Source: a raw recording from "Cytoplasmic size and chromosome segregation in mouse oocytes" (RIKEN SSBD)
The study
The authors artificially decrease or increase the cytoplasm of mouse oocytes (halving or doubling it), film controls alongside, and ask whether cytoplasmic size affects the acentrosomal spindle and chromosome segregation in meiosis I.

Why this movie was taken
It is one of many recordings made to compare oocytes of different cytoplasmic size. Whether this oocyte is halved, doubled or a control was not recorded, nor was its stage at the first frame. Left panel: fluorescence, maximum projection of 11 planes 4 µm apart; green (EGFP) is probably spindle microtubules and magenta (mCherry) probably chromosomes, both inferred. Right panel: transmitted light, middle plane only. Field 53 µm, 0.119 µm per pixel; 200 frames about 4.87 min apart, 0 to 968.7 min. Twenty-one frames are missing and black. Whole-field jumps are probably the microscope re-centring. Images are smoothed, with fixed contrast per channel and bleaching uncorrected; a weak channel may show mostly background. The recording was not chosen for its content and may be uneventful.

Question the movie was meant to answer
How do the green and magenta signals change in shape, arrangement and position over time, does the cell's outline change, and when?

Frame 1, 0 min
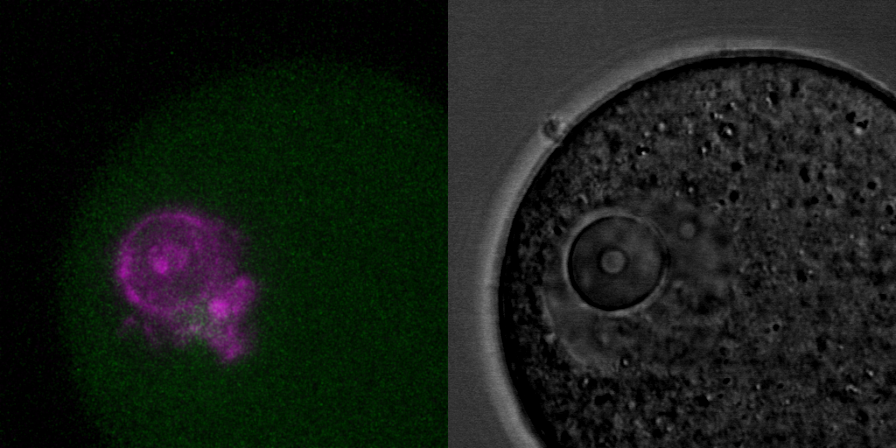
This is a mouse oocyte at or near the end of its long prophase I arrest. Normally, Cdk1 activation dissolves the nucleus (the germinal vesicle), chromosomes condense, and microtubules assemble around them without centrosomes. Many small organising centres are sorted into a bipolar spindle, which aligns the bivalents and moves to the cortex, where homologues separate and a small polar body is shed. Changing the cytoplasm alters the supply of spindle components and the dilution of nuclear factors and checkpoint signals, so the experiment asks whether size affects spindle organisation and segregation fidelity.

No spindle is evident yet. A granule-free nuclear area about 20 µm wide lies off-centre, near the cortex, and holds a nucleolus about 12 µm across with a small internal cavity. Presumed chromatin rims the nucleolus and forms clumps beside it, resembling the "surrounded nucleolus" state of fully grown, meiotically competent oocytes. The microtubule reporter is mostly diffuse in the cytoplasm, with a faint patch beside the clumps that could be early polymer. The nuclear boundary is clear only on its cortical side, so breakdown may be imminent or starting. The visible arc suggests a cell about 55–60 µm wide, smaller than a typical oocyte, perhaps halved, but this is a guess.

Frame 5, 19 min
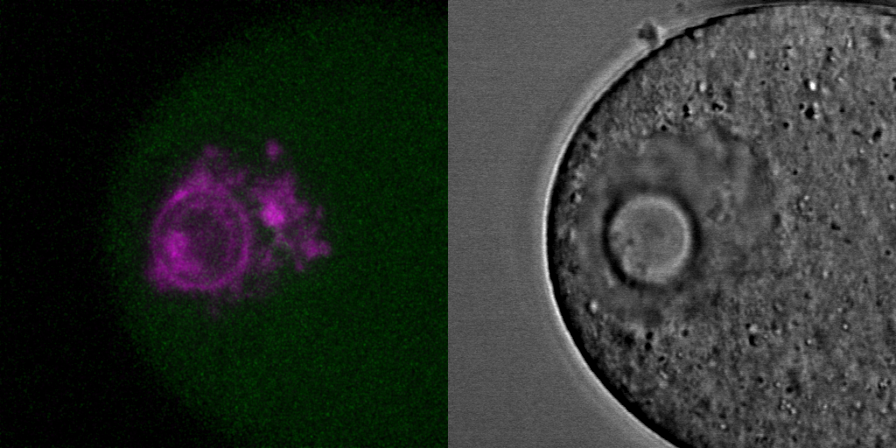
The oocyte is probably starting germinal vesicle breakdown. A smooth stretch of nuclear boundary is still visible on the side facing the cell interior at about 15 min, but by 19 min that edge is ragged and merges with the cytoplasm. This suggests that Cdk1 is dismantling the lamina and nuclear pores, although a focus shift at the same time weakens the evidence. Because that inner boundary reappeared after the first frame, its absence there was not a sign of breakdown.

The presumed chromatin is resolving into more separate clumps around the nucleolus, as expected when bivalents condense and detach from it. The nucleolus persists with its chromatin rim, so its disassembly has not clearly begun. Within the first 5 min the clumps swung around it toward the cell interior, by rotation of either the nucleus or the whole oocyte.

The patch of microtubule reporter beside the clumps weakens by 5 min and is nearly gone by 10–15 min, leaving faint specks in a diffuse cytoplasmic signal. Any early polymer was therefore short-lived or has moved out of the imaged planes, and lasting spindle assembly has not visibly begun.

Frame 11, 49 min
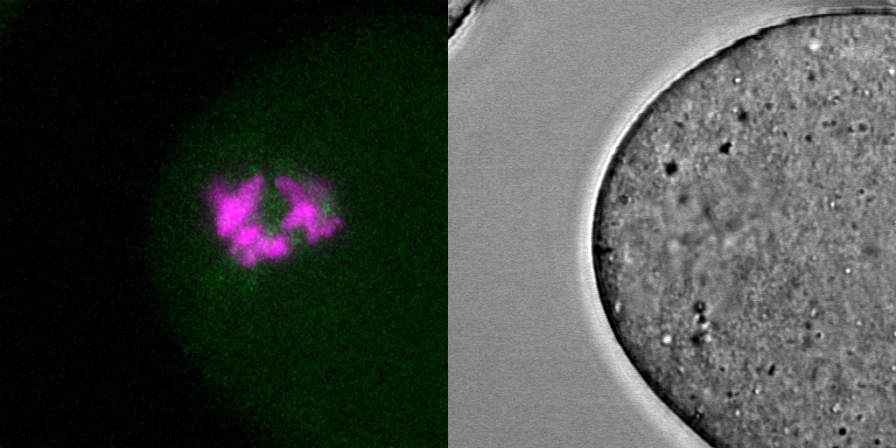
The oocyte has completed germinal vesicle breakdown and is already nucleating microtubules as it enters prometaphase. By 24 min the nucleolus has shrunk from about 10 to 7 µm, and by 29 min it and the granule-free nuclear area have dispersed, confirming the breakdown suspected earlier. Cdk1 phosphorylation probably drives this disassembly. Released from the nucleolar surface, the presumed chromatin draws together into a branched mass by 29 min and thickens and brightens by 34 min, consistent with bivalent condensation.

By 49 min the chromosomes form an open ring about 13–15 µm across. This hole appeared after the earlier collapse, so it is not a leftover nucleolar imprint. The microtubule reporter is only slightly raised at 29–34 min, but by 49 min its excess over the cytoplasm has grown more than fourfold, as an irregular network inside and around the ring with a brighter focus on the side facing the cell interior. Early polymer may be pushing chromosomes outward, and the focus may be an organising centre; no pair of poles is visible. The nearest chromatin stays about 3–6 µm from the cortex.

The cell tapers toward the side holding the chromosomes at 24–34 min, then rounds again. A rotating sphere could not look this way, so the cell itself deforms, perhaps because cortical tension or cytoplasmic mechanics change as the nucleus breaks down.

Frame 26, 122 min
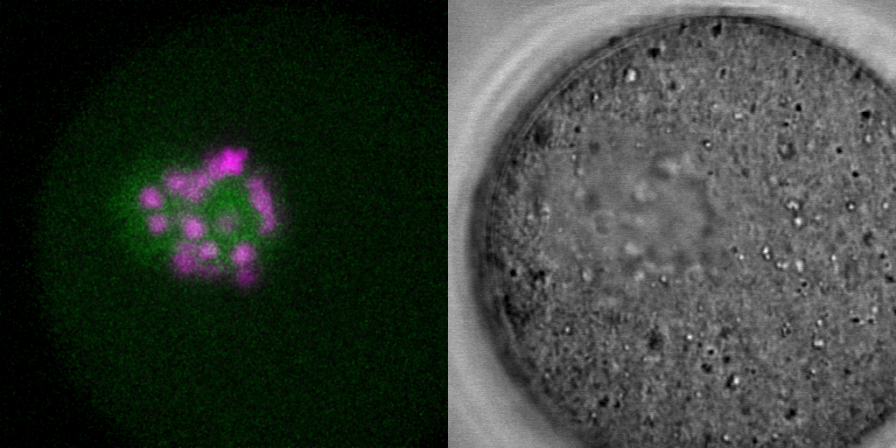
The oocyte is in prometaphase, enlarging an acentrosomal microtubule mass from the chromosomes outward. By 73 min the fused chromosome ring has resolved into discrete rounded bodies, consistent with fully condensed bivalents; about 12–15 can be told apart, fewer than the expected 20, probably because they overlap in projection. The microtubule reporter, already strong at 54–63 min, keeps accumulating without a sudden start and gains a further 40–50% between 73 and 112 min. Most chromosomes lie around the edge of this mass, as expected if RanGTP-driven polymer pushes them onto its surface. A granule-poor zone persists around the assembly.

The early network with bright foci smooths into a compact mass by 73 min. That mass grows from about 17 by 11 µm to 21 by 14 µm by 122 min, and from 78 min its long axis points roughly toward the nearest cortex. This may be an early spindle axis, although no focused poles are visible and the chromosomes still cover it, so bipolar sorting is at best incomplete.

The nearest chromosomes go from about 5 to 13 µm from the cortex by 97 min and lie about 11 µm away at 122 min, through inward movement, rotation or rounding of the cell.

The outline is now round and about 56 µm across, which supports my small-cell estimate and would fit a halved oocyte; the imaged planes may not span the whole cell.

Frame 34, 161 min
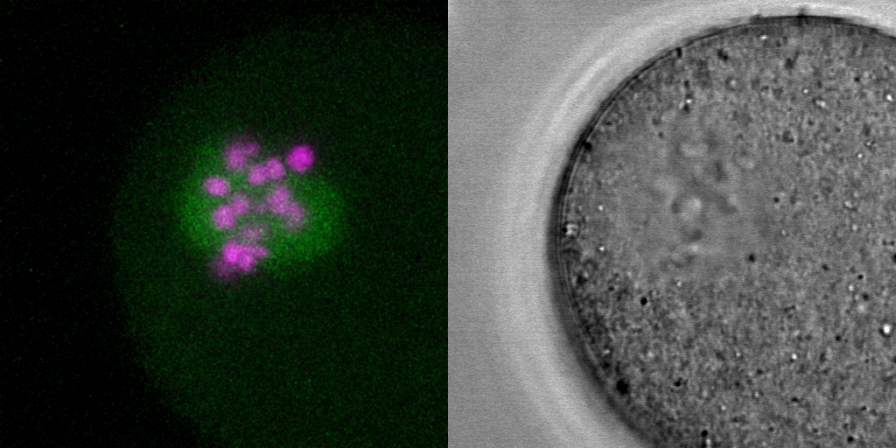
The oocyte is gathering its chromosomes across the microtubule mass, so the spindle axis becomes easier to see. The mass itself scarcely lengthens: it stays about 20–21 µm long and 14–15 µm wide, with the same long axis, roughly perpendicular to the nearby cortex, and its total reporter signal levels off by about 131 min. What changes is the chromosomes. They still cover the mass at 136 min, when close to 20 bodies can be made out, supporting overlap as the reason for my lower count. By 146–161 min they form a loose, irregular band across the axis, about 17 µm long, with one body set apart at an end, and leave chromosome-free microtubules projecting toward the cortex and toward the cell interior.

This suggests early congression on a weakly bipolar spindle, although rotation of the assembly could contribute. Kinesin-5 sliding and the sorting of organising centres probably maintain the elongated form, though neither is visible, and the ends remain broad and unfocused.

The nearest chromosomes are about 9–11 µm from the cortex. The cell rolls and depth is hidden, so this small change does not show spindle migration. The smooth, round outline still fits a cell about 56 µm wide.

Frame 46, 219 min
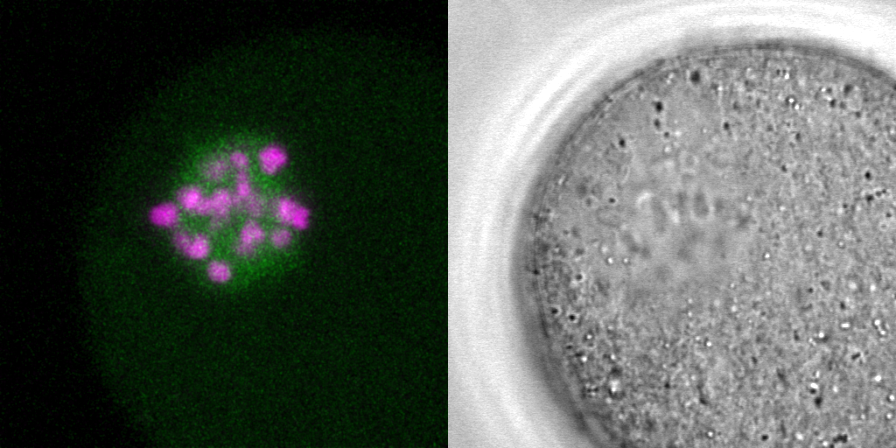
The oocyte remains in prometaphase, and its spindle axis turns while its chromosomes lose their loose band. By 180–190 min the chromosomes leave the band and surround the microtubule mass, with a few across its middle. Meanwhile the long axis of the mass does not vanish but swings steadily, by about 30° by 190 min and about 70° by 219 min. It changes from pointing at the nearest cortex to lying roughly parallel to it. The mass shortens only from about 20 to 18 µm at 185–190 min before returning to 19–20 µm, so it is tilted or slightly rounder then, not simply end-on.

The granules and the direction of the spindle from the cell centre turn by only about 10–15° over the same time. Most of the swing is therefore reorientation of the spindle within the cytoplasm, or tumbling out of the viewing plane.

By 200–219 min the microtubule reporter again extends past the chromosomes at two broad ends without focused poles. The chromosomes stay scattered over about 17–19 µm, some on the flanks, so the congression I inferred at 161 min was transient or exaggerated by viewing angle. Their attachments are probably still being reworked. The assembly's centre stays about 12–13 µm from the cell centre in projection and the outline stays round, so migration is not evident.

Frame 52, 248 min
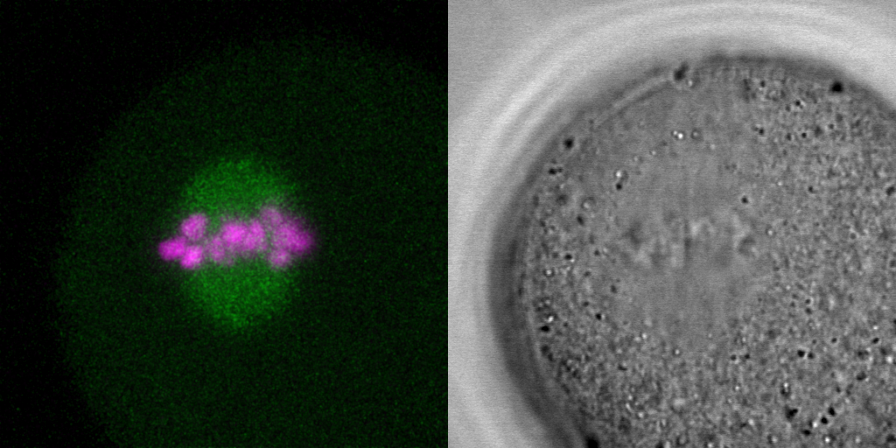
The oocyte now has a clearly bipolar spindle and is gathering its chromosomes toward the spindle equator, though it remains in prometaphase. Between 219 and 234 min the chromosomes' spread along the spindle axis falls from about 16 to 9 µm. It loosens slightly at 243 min, then tightens to about 7 µm by 248 min. The microtubule reporter fills two broad, chromosome-free halves on either side, spanning about 20 µm. In other mouse oocytes, bivalents form a belt around the spindle and are then aligned by chromokinesins and maturing kinetochore attachments; that is probably happening here. Some tilting of the spindle into side view could exaggerate the narrowing.

The axis, which had swung steadily until 219 min, now holds its direction within about 10°, so it looks established. The chromosome band, about 19 µm wide, overhangs the spindle flanks and is still uneven, so alignment is incomplete. The spindle ends are rounded, without focused poles. Spindle and surroundings form a granule-poor zone, and no migration toward the cortex is evident.

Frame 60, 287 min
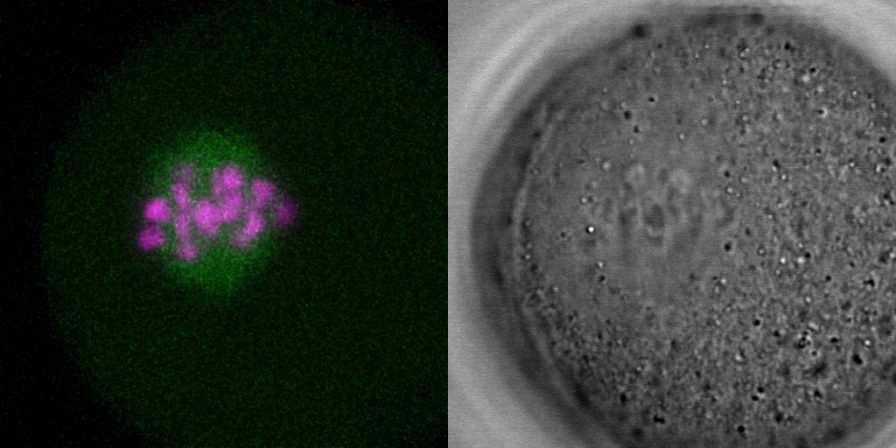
The oocyte stays in prometaphase: it keeps its bipolar spindle but does not hold its chromosomes in a tight plate. The chromosomes' spread along the spindle axis grows from about 7 µm to 12 µm or more by 263 min, narrows to about 8 µm at 273 min, then widens to about 12 µm by 282–287 min. The tight band at 248 min was therefore not a stable metaphase plate.

Two processes could explain this. Bivalents may be oscillating while weak or incorrect kinetochore attachments are released and remade, probably through Aurora B/C activity. Alternatively, the spindle may be rocking, so that a belt of chromosomes is viewed more obliquely; the rapid return at 273 min and the joint tilting of the band favour some rocking. Both may contribute.

The microtubule reporter still spans about 20 µm, with broad, rounded ends and no focused poles. The spindle has not clearly migrated toward the cortex, the outline stays round, and no homologues have visibly separated into two groups, so anaphase has not begun.

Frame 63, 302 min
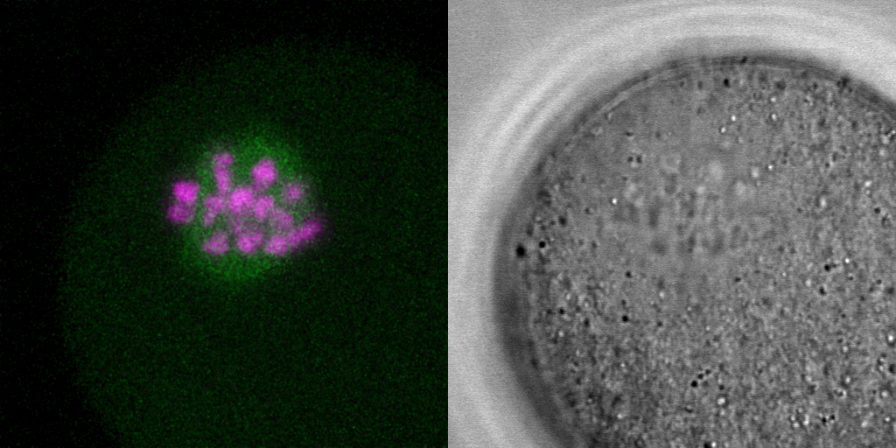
The oocyte remains in prometaphase with a bipolar spindle, and its bivalents are still not drawn into a metaphase plate. They separate into more distinct bodies, scattered over about 12 µm along the spindle axis and 19 µm across it. By 297–302 min some sit well out in each half of the spindle and others near the middle. This wide spread has lasted about 20 min without the quick narrowing seen at 273 min, which favours truly incomplete alignment over rocking alone, although an obliquely viewed belt is still possible. Probably many kinetochore attachments are still being corrected. The microtubule reporter still spans about 19 µm, with blunt ends.

The chromosome band, spindle axis and granule-poor zone turn together by roughly 30°, while granules move along the neighbouring cortex. This suggests that the whole oocyte is rotating, rather than the spindle turning within it. The spindle may have come slightly closer to the cortex, but the oocyte's rolling and shifting make this uncertain. The outline stays round, and the scattered bodies do not form two segregating groups, so anaphase has not begun.

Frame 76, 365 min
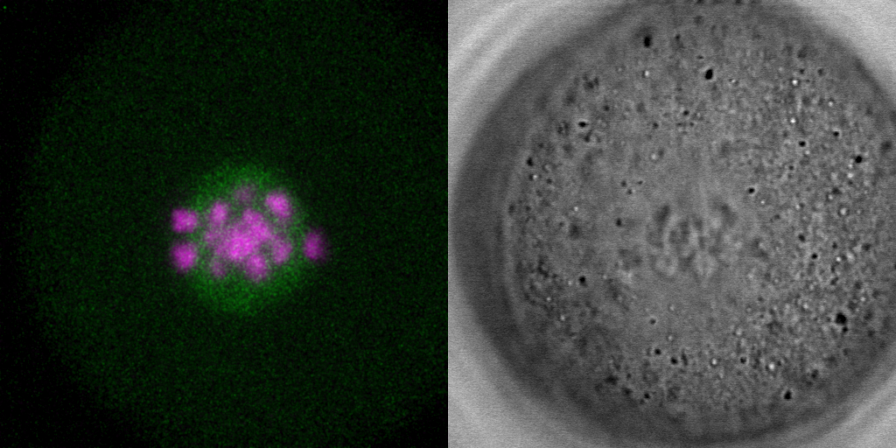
The oocyte now seems to hold its bivalents in a better-formed equatorial band than I credited at 302 min. Their spread along the spindle axis falls to about 8 µm by 312 min and 5–6 µm by 321 min, and the band stays narrow, though uneven, through 355 min. By 365 min it has opened to about 10 µm while new granules come into view, so the oocyte has probably rolled and shows the belt obliquely. This revises my earlier preference for incomplete alignment, although some loss of alignment remains possible.

A few chromosomes still overhang the flanks of the spindle, which stays short and broad, about 18–20 µm long, with blunt ends. Late prometaphase or early metaphase fits, with the checkpoint probably still restraining APC/C; homologues have not separated.

The spindle now lies closer to the cell centre in projection. The blurred rim suggests a focal plane away from the equator, so rolling could have hidden its offset in depth; migration is not shown.

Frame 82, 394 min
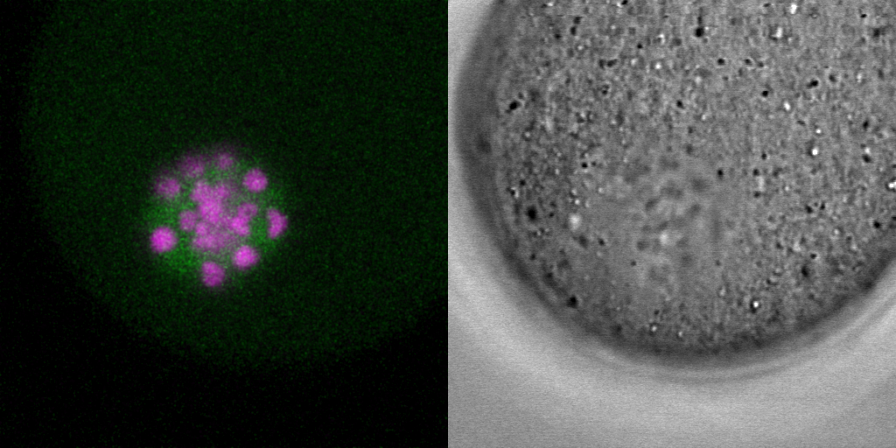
The oocyte has probably rolled until its bipolar spindle is viewed nearly end-on, revealing the chromosome belt's face. Granules are replaced by others as the chromosomes spread from an oblique band into a round rosette about 16 µm across by 385 min, with peripheral bodies surrounding an inner group. Many of these bodies come into view together in the single transmitted-light plane at 380–385 min, which favours a fairly flat plate over bivalents scattered through a sphere. About 20 can be told apart, the expected number of bivalents.

The microtubule halves largely disappear behind this rosette, so their apparent loss need not mean depolymerisation. By 394 min they reappear mainly on one side while the chromosomes opposite dim, suggesting tilt. Late prometaphase or metaphase still fits; anaphase has not visibly begun.

In projection, the spindle goes from about 5 to 13 µm from the cell centre. Rolling could expose an offset hidden in depth, as suspected earlier, but some migration cannot be excluded.

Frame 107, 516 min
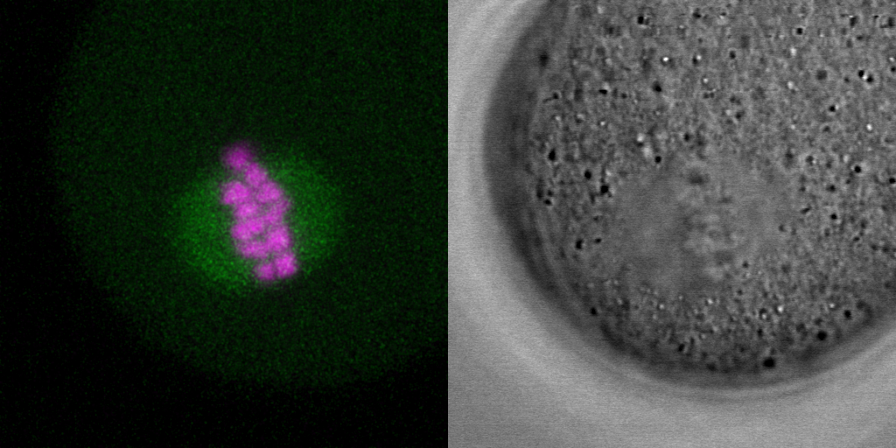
The oocyte now appears to be in metaphase I, with its bivalents held in a compact plate and no sign of homologues separating. The chromosome rosette stays face-on through about 428 min. It then tilts, exposing one spindle half on the cortical side by 438–458 min, and by 497 min lies edge-on as a band about 16 µm long and 5 µm wide between two microtubule-filled halves. This supports my reading that the rosette was a flat plate seen end-on. Different granules come into view, so rolling of the oocyte probably explains much of the turn, though the spindle may also rotate inside it.

At 477–497 min several bivalents look like short bars lying roughly along the spindle axis, suggesting that homologues are being pulled toward opposite poles and stretched. The plate widens slightly to about 6 µm by 516 min, probably through tilt.

The spindle remains a broad, blunt barrel about 20 µm long. At 414–443 min its centre lies about 16 µm from the cell centre and its outer side only about 3–5 µm from the cortex, closer than seen before. By 516 min the projected gap is about 9 µm again. Rolling can shorten this distance only in appearance, so the spindle is truly eccentric, about 8 h after nuclear breakdown, but whether it migrated there or was hidden in depth earlier cannot be told.

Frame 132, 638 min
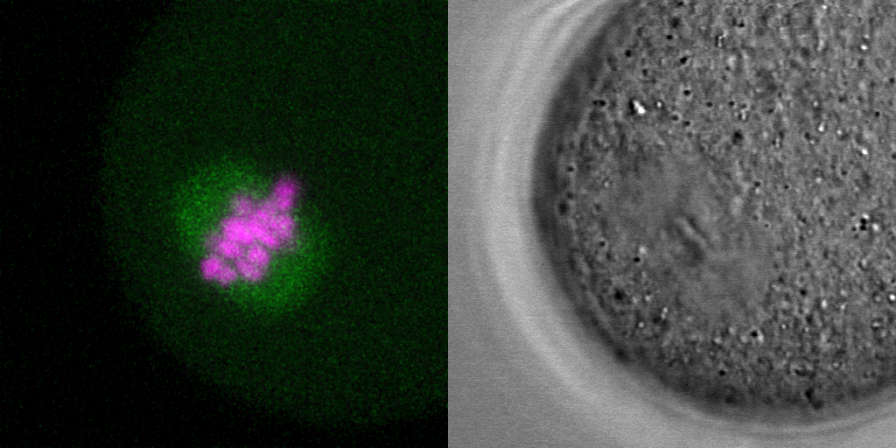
The oocyte stays in metaphase I, about 10 h after nuclear breakdown, and has not separated its homologues. The plate tilts slightly at 555 min, lies nearly edge-on at 574 min, opens at 599 min into a face-on rosette of nearly 20 bodies about 14 µm across, then returns to an edge-on band by 638 min. The surrounding granules are replaced too, so the oocyte is probably still rolling, and the alternating band and rosette again support a flat plate.

Bar-like bivalents lie along the spindle axis at 535, 574 and 638 min, consistent with homologues held under tension. In other mouse oocytes, anaphase and first polar body extrusion follow 7–9 h after breakdown (PMC6168559), so anaphase is late. Checkpoint signalling, possibly stronger in a small cytoplasm, or imaging stress could be restraining APC/C.

The spindle keeps its broad halves, about 20–22 µm long. In projection its centre lies about 11 µm from the cell centre at first, 18 µm at 599 min and 13 µm now. At 584–613 min its outer side comes within about 2–3 µm of the cortex, so the spindle lies close beneath the cell surface; at other times rolling hides part of that closeness in depth. Because this distance rises and falls with rolling, it does not show when the spindle reached the cortex.

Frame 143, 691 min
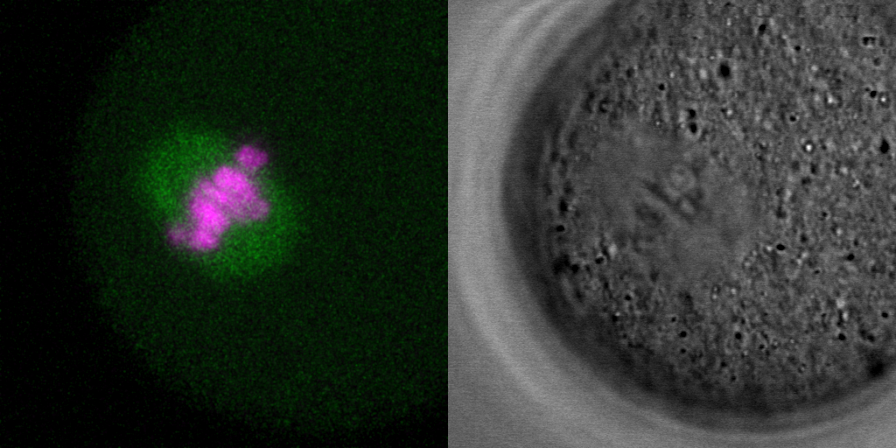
The oocyte remains in metaphase I about 11 h after nuclear breakdown, still holding its homologues together. The plate tilts open at 662–672 min into an oblique rosette of separate bodies about 16 µm long, then returns to an edge-on band by 681–691 min. New granules come into view around it, so continued rolling explains this better than chromosomes dispersing and realigning.

The plate is not perfectly ordered, however. At 681 min one or two bivalents sit about 5 µm off its midline, on the side toward the cell interior, and by 691 min this projection is shorter while another body stands apart at the plate's edge. These could be bivalents oscillating while attachments are corrected, or residual tilt. Even a few such chromosomes could prolong checkpoint signalling, though delayed APC/C activation has other possible causes.

Bar-like bivalents along the spindle axis at 681–691 min again suggest tension. The spindle stays about 20 µm long and blunt-ended, and its chromosomes remain about 17 µm from the nearest cortex, so neither anaphase nor migration is evident.

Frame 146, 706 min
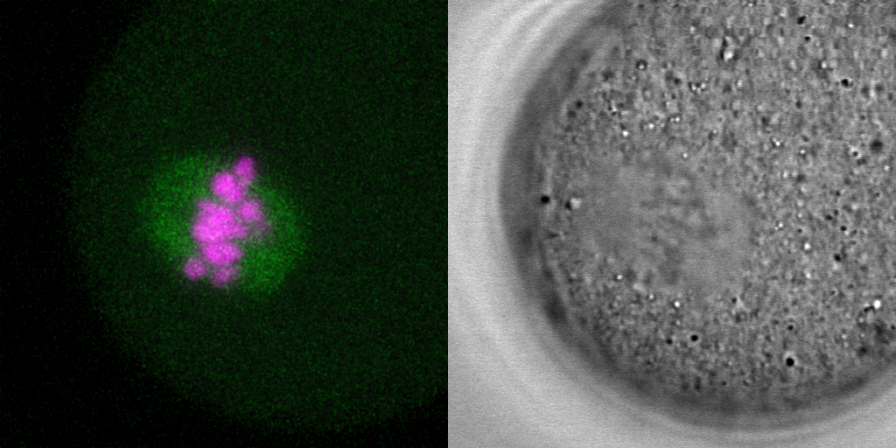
The oocyte remains in metaphase I, with no sign that homologues are separating. By 696 min the plate has opened from a compact, nearly edge-on band into a looser one of distinct bodies, about 15 µm long and 7–8 µm wide, and it stays loose through 706 min. Plate and spindle axis turn together by roughly 20°, and different granules surround them, so further rolling of the oocyte probably explains much of this opening. The bodies toward the cell interior are dimmer, as expected if part of a tilted plate lies at another depth.

Tilt may not explain everything: a small group on that inner side stays off the main band throughout, so the off-midline bivalents suspected at 681 min could be persistently misaligned and still feeding the checkpoint. The bar-like bivalents remain visible at 696 min but look like short clumps by 706 min, which tilt or focus could cause without any loss of tension.

The spindle stays blunt, about 19–20 µm long, and shows no clear approach to the cortex.

